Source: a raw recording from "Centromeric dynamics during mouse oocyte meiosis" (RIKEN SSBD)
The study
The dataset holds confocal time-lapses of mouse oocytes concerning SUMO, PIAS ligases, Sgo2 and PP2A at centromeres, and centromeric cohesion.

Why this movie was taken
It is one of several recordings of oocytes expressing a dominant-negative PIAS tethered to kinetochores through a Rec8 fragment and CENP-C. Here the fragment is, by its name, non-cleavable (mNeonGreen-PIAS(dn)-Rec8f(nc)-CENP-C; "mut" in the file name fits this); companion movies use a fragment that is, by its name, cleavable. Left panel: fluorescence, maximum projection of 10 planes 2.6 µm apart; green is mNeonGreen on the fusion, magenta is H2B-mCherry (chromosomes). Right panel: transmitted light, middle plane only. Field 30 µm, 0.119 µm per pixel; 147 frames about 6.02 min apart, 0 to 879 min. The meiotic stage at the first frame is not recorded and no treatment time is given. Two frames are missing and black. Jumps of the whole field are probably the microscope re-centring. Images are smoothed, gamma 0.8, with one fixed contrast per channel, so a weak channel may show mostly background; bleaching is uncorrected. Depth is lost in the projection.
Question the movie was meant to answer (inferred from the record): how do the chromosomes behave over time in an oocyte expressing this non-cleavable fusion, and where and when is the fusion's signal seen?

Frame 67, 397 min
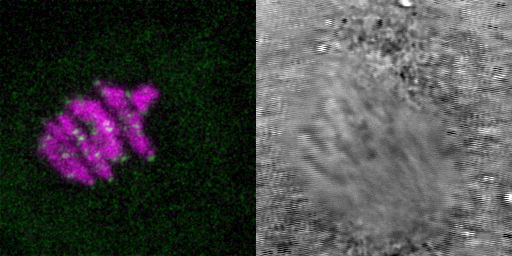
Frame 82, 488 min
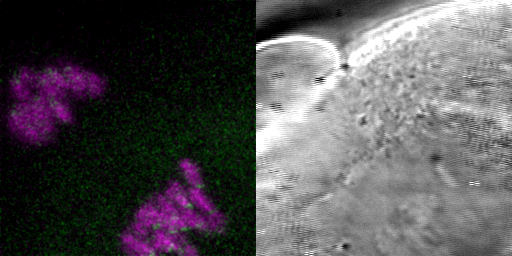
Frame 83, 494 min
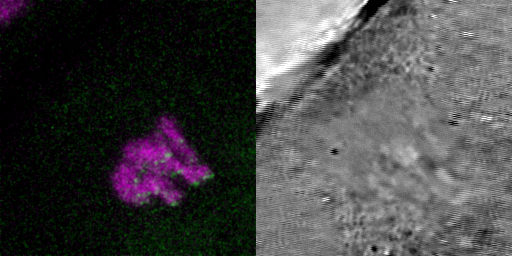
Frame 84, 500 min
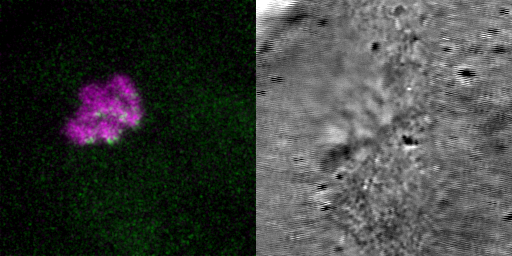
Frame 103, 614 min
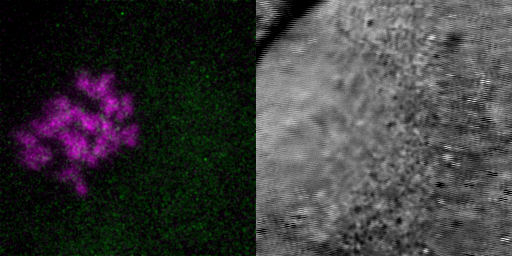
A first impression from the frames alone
The kinetochore-targeted fusion spreads over all the chromatin as the oocyte leaves meiosis I, then goes. Seen: fusion is in discrete foci at 500 min, the mass carries a diffuse mNeonGreen haze at 524-548 min (peak near 542), and the haze is back to its earlier level by about 584 min. By the earlier measurement mNeonGreen rises about fourfold and H2B-mCherry less than twofold, so packing alone does not account for it. Known: Cdk1 activity falls at exit from meiosis I and rises again for meiosis II. Inference: chromatin binding by the PIAS or CENP-C part may be blocked by Cdk1-dependent phosphorylation and briefly allowed here. A PIAS inhibitor moving from kinetochores to arms would also change where SUMO ligation is blocked. The companions show it with either linker, so linker cleavage is not the cause.

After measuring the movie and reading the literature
Kinetochore-targeted PIAS fusion coats whole chromosomes after meiosis I
In all five mouse oocytes examined that finished the first meiotic division, an engineered protein aimed at kinetochores briefly lit up the rest of the clumped chromosomes too, and in four of the five this was more than crowding of its bright spots can explain.

No kinase was manipulated and there is no PIAS-only, CENP-C-only or free-mNeonGreen control, so what drives this is untested. What is seen is narrower and solid: in 5 of 5 dividing oocytes (four non-cleavable, one cleavable) the PIAS(dn)-Rec8f-CENP-C fusion appears over the whole chromatin mass in telophase I and leaves as it unravels. In the one oocyte that never divides, L45, arms stay dark.

In the main movie, green between foci, divided by H2B, goes from about zero in metaphase I to 0.19 in telophase and back to 0.03. Summed green per chromosome set rises from 66k to 114k and falls to 48k, while H2B changes little. Foci remain visible inside the haze.

Packing alone was the main worry. I squeezed each real anaphase image into its telophase outline with intensity conserved. Observed green/H2B exceeds the prediction in 4 of 5: main 0.32 against 0.15-0.21, L7 about 0.40 against 0.17-0.20, L50 0.27 against 0.15, L6 up to 0.32 against 0.16-0.17. L10 goes against it: from frame 74 packing accounts for everything, its ratio having risen earlier. The maximum projection, coarse planes and some red saturation could inflate ratios in a dense mass, but L6 rises while its H2B dims. Bleed-through is excluded by bright H2B without green late in main and in L45.

The first reader's picture of fusion leaving kinetochores for arms is not supported. In main, focus contrast barely changes as the haze appears; in L7 and L50 it drops at anaphase, and in L50 it recovers with the haze. Nor does the cytoplasm dim, so the source is unknown. After the haze goes, foci are weaker too.

My best explanation is transient chromatin binding when M-phase kinase activity falls. A stronger haze soon after nuclear breakdown, fading through prometaphase, fits, but falling expression would also give that. Which domain binds is unknown, and trapping of any soluble protein is possible. Linker cleavage is not required.

The source is probably Ding et al. 2018, listed in PMC12436617, which I could not open; these movies are its Fig. 4A-C by file name. The nearest paper opened, PMC6679583, shows worm PIAS and SUMO surging after anaphase I onset, but between chromosomes. What is left as new is a chromatin-wide, reversible coating by this engineered fusion in mouse oocytes. If it binds arms functionally, which is untested, its dominant-negative effect may not be strictly centromeric.

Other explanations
1. Crowding of foci and blur (about 10% as main cause overall). Against: intensity-conserving warp, observed versus predicted G/R: main 0.32 v 0.15-0.21, L7 0.39-0.41 v 0.17-0.20, L50 0.26-0.28 v 0.14-0.15, L6 0.23-0.32 v 0.16-0.17. For: in L10, warping f74 predicts haze 20-27 and G/R 0.26-0.27, equal to the observed 23-29 and 0.25-0.28. L10's G/R was already up by f74 (0.26 v 0.16-0.18 in metaphase), so its rise came earlier or has another cause.
2. Projection, 2.6 µm planes, depth, focus (about 10%). The projection could under-count H2B in a dense mass and inflate ratios; red saturation adds to this. Against: H2B in the same pixels is the control; L6 rises without H2B brightening. Not fully excluded without stacks.
3. Bleed-through or clipped black level (under 3%). Against: bright H2B in L45 and in meiosis II of main gives floor about zero. Clipping (20-40% of background pixels at zero in some frames) biases low values by a few units only.
4. Linker cleavage freeing PIAS(dn) (under 5%). Against: four non-cleavable oocytes.
5. Trapping of any soluble protein in telophase chromatin (about 20%). No free-mNeonGreen control exists here.
6. New synthesis then loss (about 5%). Against: rise and fall within about 80 min, in step with packing.

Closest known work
Nearest opened: PMC6679583 (passages read). In C. elegans oocytes GFP::GEI-17 (PIAS) and SUMO rise after anaphase I onset and then fall. Same: transient PIAS surge at exit from meiosis I. Differs: between the segregating chromosomes, not over them; minutes, not an hour; worm, native protein.
PMC12436617 (passages read): says PIAS/SUMO is required for pericentromeric cohesin after anaphase I, citing Ding et al. 2018, and discusses partial loss of cyclin B1-Cdk1 between divisions; does not describe this localisation.
PMC4268692 (passages read): SUMO on chromatin in worm embryo mitosis, falling in anaphase, present in telophase nuclei.
PMC5241120, PMC3531500 (search openings only): Cdk1-regulated kinetochore assembly; CENP-A assembly timing in fly meiosis with CENP-C. Not chromatin-wide CENP-C.
Ding et al. 2018 (no PMC id, not opened): probably the same movies.
Left as new: the chromatin-wide, reversible haze of this engineered fusion in mouse telophase I.

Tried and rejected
A foci-only crowding simulation was too weak, since foci alone made about a third of the starting sum; replaced by the intensity-conserving warp of the whole image.
Dropped claims: that focus contrast is stable everywhere (it falls at anaphase in L7, 49-62 to 29-33, and L50, 53-59 to 30, and in L50 recovers to 57 with the haze), and that the cytoplasm is the likely source (no depletion).
Arm-side measure (main G/R 0.008 at f84 to 0.19 at f90) picks the greener-poor half in each frame; in metaphase that half, which contains foci, already reads 0.10-0.12 in main and 0.15-0.16 in L7, so it is supporting evidence only.
Weak repeats: early telophase of L6 is cut by the field edge; L10 may follow the polar-body set. L50 summed H2B per set also rises (420k to 588k by f90), so its per-set green rise is partly geometric. L7 keeps a haze ratio of 0.08 in meiosis II while its cytoplasm brightens.
Cleavable v non-cleavable, and PIAS v CENP-C, could not be compared. The last two searches were refused.

